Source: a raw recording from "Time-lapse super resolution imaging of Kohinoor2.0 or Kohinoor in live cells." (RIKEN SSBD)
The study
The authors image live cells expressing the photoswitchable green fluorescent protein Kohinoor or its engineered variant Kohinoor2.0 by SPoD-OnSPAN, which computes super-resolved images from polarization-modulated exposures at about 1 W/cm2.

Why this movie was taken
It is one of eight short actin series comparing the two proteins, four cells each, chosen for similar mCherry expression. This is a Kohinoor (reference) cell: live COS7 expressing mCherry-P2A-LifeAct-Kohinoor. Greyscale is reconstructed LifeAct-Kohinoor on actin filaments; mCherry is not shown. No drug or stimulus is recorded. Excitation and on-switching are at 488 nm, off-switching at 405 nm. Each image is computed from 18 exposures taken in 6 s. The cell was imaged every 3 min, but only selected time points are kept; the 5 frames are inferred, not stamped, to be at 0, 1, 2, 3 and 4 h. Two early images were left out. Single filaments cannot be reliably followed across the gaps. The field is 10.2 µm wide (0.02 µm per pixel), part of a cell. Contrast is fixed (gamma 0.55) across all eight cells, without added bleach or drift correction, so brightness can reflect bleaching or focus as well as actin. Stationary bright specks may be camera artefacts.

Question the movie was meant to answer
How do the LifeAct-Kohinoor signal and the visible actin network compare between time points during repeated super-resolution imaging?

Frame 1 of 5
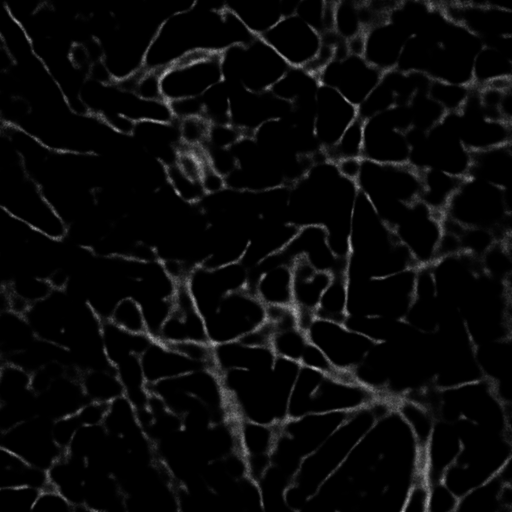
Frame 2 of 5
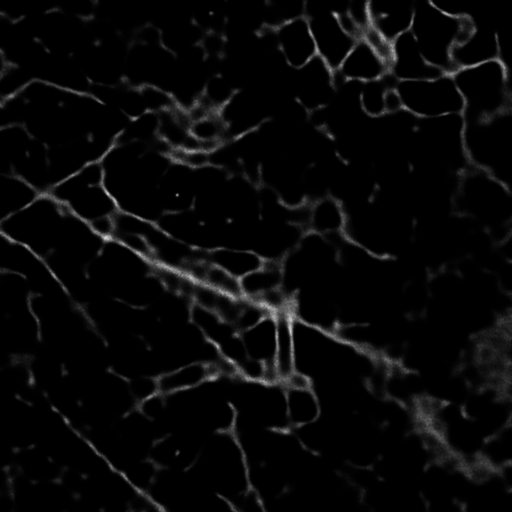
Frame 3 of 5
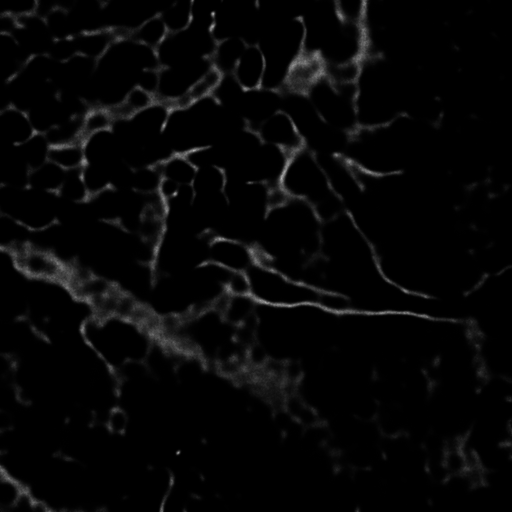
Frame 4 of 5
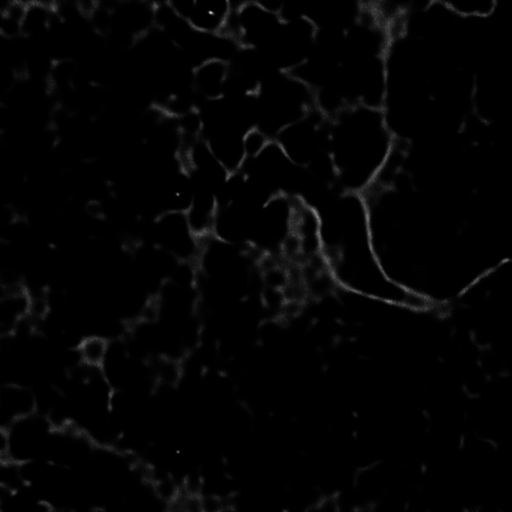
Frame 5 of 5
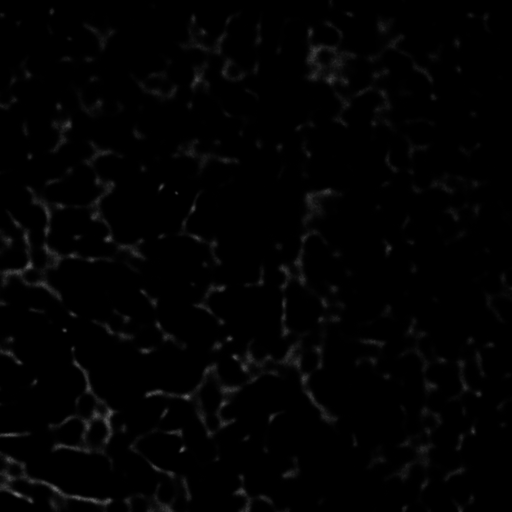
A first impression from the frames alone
A three-armed actin layout may persist for an hour, with the gap closing and one arm bowing out. At 2 h a curved strand descends from above and a long, slightly wavy strand comes in from the left. Both head for the same spot, just short of a weak third strand. At 3 h two bundles converge at nearly that spot and the third strand leaves from it. The notes measured a kept stretch (about 1.5 µm, within about 0.05 µm) that brightened by about a quarter, with the third strand brightening several-fold. What may be new is that all three arms, and not just one stretch, could be the same layout. The once nearly straight left arm would now arch upward to a hooked end, and the meeting point would have closed. Since most signal fell over this hour, the brightening opposes bleaching. Local zippering of bundles at an adhesion or crosslinked anchor would fit, with slack in the bowed arm. Matching the left arm across the gap is inference.

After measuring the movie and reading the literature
One actin strand persists; three-armed layout unproven
In one cell a bent 1.6-micrometre actin strand lies in the same place in two images thought to be an hour apart, but neither the bowing of the left arm nor the lasting of the whole three-armed layout could be shown.

The test that would settle this, following the site through the omitted 3-min images with adhesion and focus references, cannot be run from this file. What remains is one event, in one cell, in one frame pair whose times are inferred.

One part is real. A bent actin strand about 1.6 µm long occupies the same track in frames 3 and 4, with a median offset of 0.026 µm. Its 75-pixel matching run is the longest of 24 pairs in six movies, and 0 of 750 pairs of different cells reach it. It was top at 18 of 18 detector settings, though at a few coarse settings it splits and single random draws are as long. It gained about 30% while the field fell to 0.38. It was absent in frames 1, 2 and 5.

The full layout is not shown. The left arm's lower part at 3 h lies 0.31 µm from the long 2 h strand, no better than random placement, and that strand's old track is almost empty. As the same arm it would need roughly 1 µm more visible contour (3.60 to 4.56 µm), unless material came from further left. In the first reader's favour, its spacing from the descending arm fell at five of five places, so sideways approach is not excluded. The raised hook overlies another strand already present at 2 h, within 0.04 µm. I first took this as evidence against bowing, but over the whole field such overlap is expected by chance at 4 of 5 settings, so it is only suggestive. The third strand is about four times brighter but displaced 0.09 µm, with a marginal match (p 0.05-0.24). The gap narrowed from about 0.65 to 0.2 µm and did not close.

Brightening here is not distinctive: about a third of blocks brightened, and kept stretches in other cells can gain signal as their field dims. Each frame is reconstructed from 18 exposures, and SPoD-type methods use a sparsity constraint, so gap size and fold change could be exaggerated; the coincident track is harder to explain that way. Focus cannot be excluded, although widths barely changed and a Z-drift compensator was fitted.

Shorter kept stretches occur in 3 of 5 other movies. The passages read of the source paper, PMC8350982, do not discuss such events. In PMC7877910, thin cortical stress fibers last from minutes to more than 1.5 h and often associate; only another instance is left as new.

Conclusion: ordinary turnover around one long-lived segment, about 65% likely. Zippering, anchoring and slack are untested.

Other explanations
1. Same three-armed layout, bundles drawn together and left arm bowed.
For: three arms aim at about one spot, the gap narrowed, left-to-descending spacing fell at five of five places.
Against: left arm 0.31 µm off with no match, third strand marginal, and the arm would have to gain about 1 µm of visible contour unless material came from further left. The hook overlap is weak evidence against. About 0.17.

2. Focus or axial change revealing another layer.
For: no focus reference; many structures swap.
Against: strand widths barely change, a Z-drift compensator was fitted, and Fig. 5's caption says same focal depth. About 0.12.

3. Reconstruction. Each frame is computed from 18 exposures. SPoD-type methods use a sparsity constraint and tuned regularisation, so faint strands may be cut to zero; the gap size, the 4x rise and the 'empty' track could be exaggerated. The raw averages are not available here, so this was not tested. It is unlikely to place a bent strand on the same track twice. About 0.05 as the whole account.

4. Chance overlap, drift or repeated frame for the kept stretch: 0 of 750 cross-cell pairs, overlap at zero shift, rest of field different. Below 0.01.

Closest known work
Nearest: PMC7877910 (opened, passages), cortical stress fibers in U2OS and MEF. Same: thin cortical bundles have a half-life of about 25 min, variable from a few minutes to more than 1.5 h, often associate dynamically with each other, and may attach to pre-existing bundles or adhesions. Differs: cell lines, 10-30 s imaging, adhesion and myosin labels. Left as new: only one further instance, in COS7 with LifeAct-Kohinoor.

PMC5708734 (opened, passages): Lifeact clusters act as nodes linking filaments and remodel over seconds to tens of seconds; faster and smaller.

PMC4714978 (abstract only): arcs fuse laterally into thick bundles; flowing, larger structures.

PMC8350982 (source, opened): same movies, no analysis of this event.

PMC9637731 (opened): SPoD uses a sparsity penalty; brightness caveat only.

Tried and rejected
- My own earlier claim that the hook was already another strand at 2 h: locally p=0.0004-0.002, but whole-field p=0.72-0.94 at 4 of 5 settings. Downgraded to suggestive.
- Whole-field registration: the best shift for frames 3-4 (r=0.109, at the search edge, against 0.080 at zero) contradicts the kept stretch; no drift correction applied.
- Matching the 3 h left arm to either 2 h left strand: failed.
- Brightening as special to this site: 35% of blocks brightened between frames 3 and 4 despite the 0.38 global ratio.
- Positive control: the same frame shifted 1 px gives a 590-px run.
- Literature searches for zippering and buckling gave nothing closer.

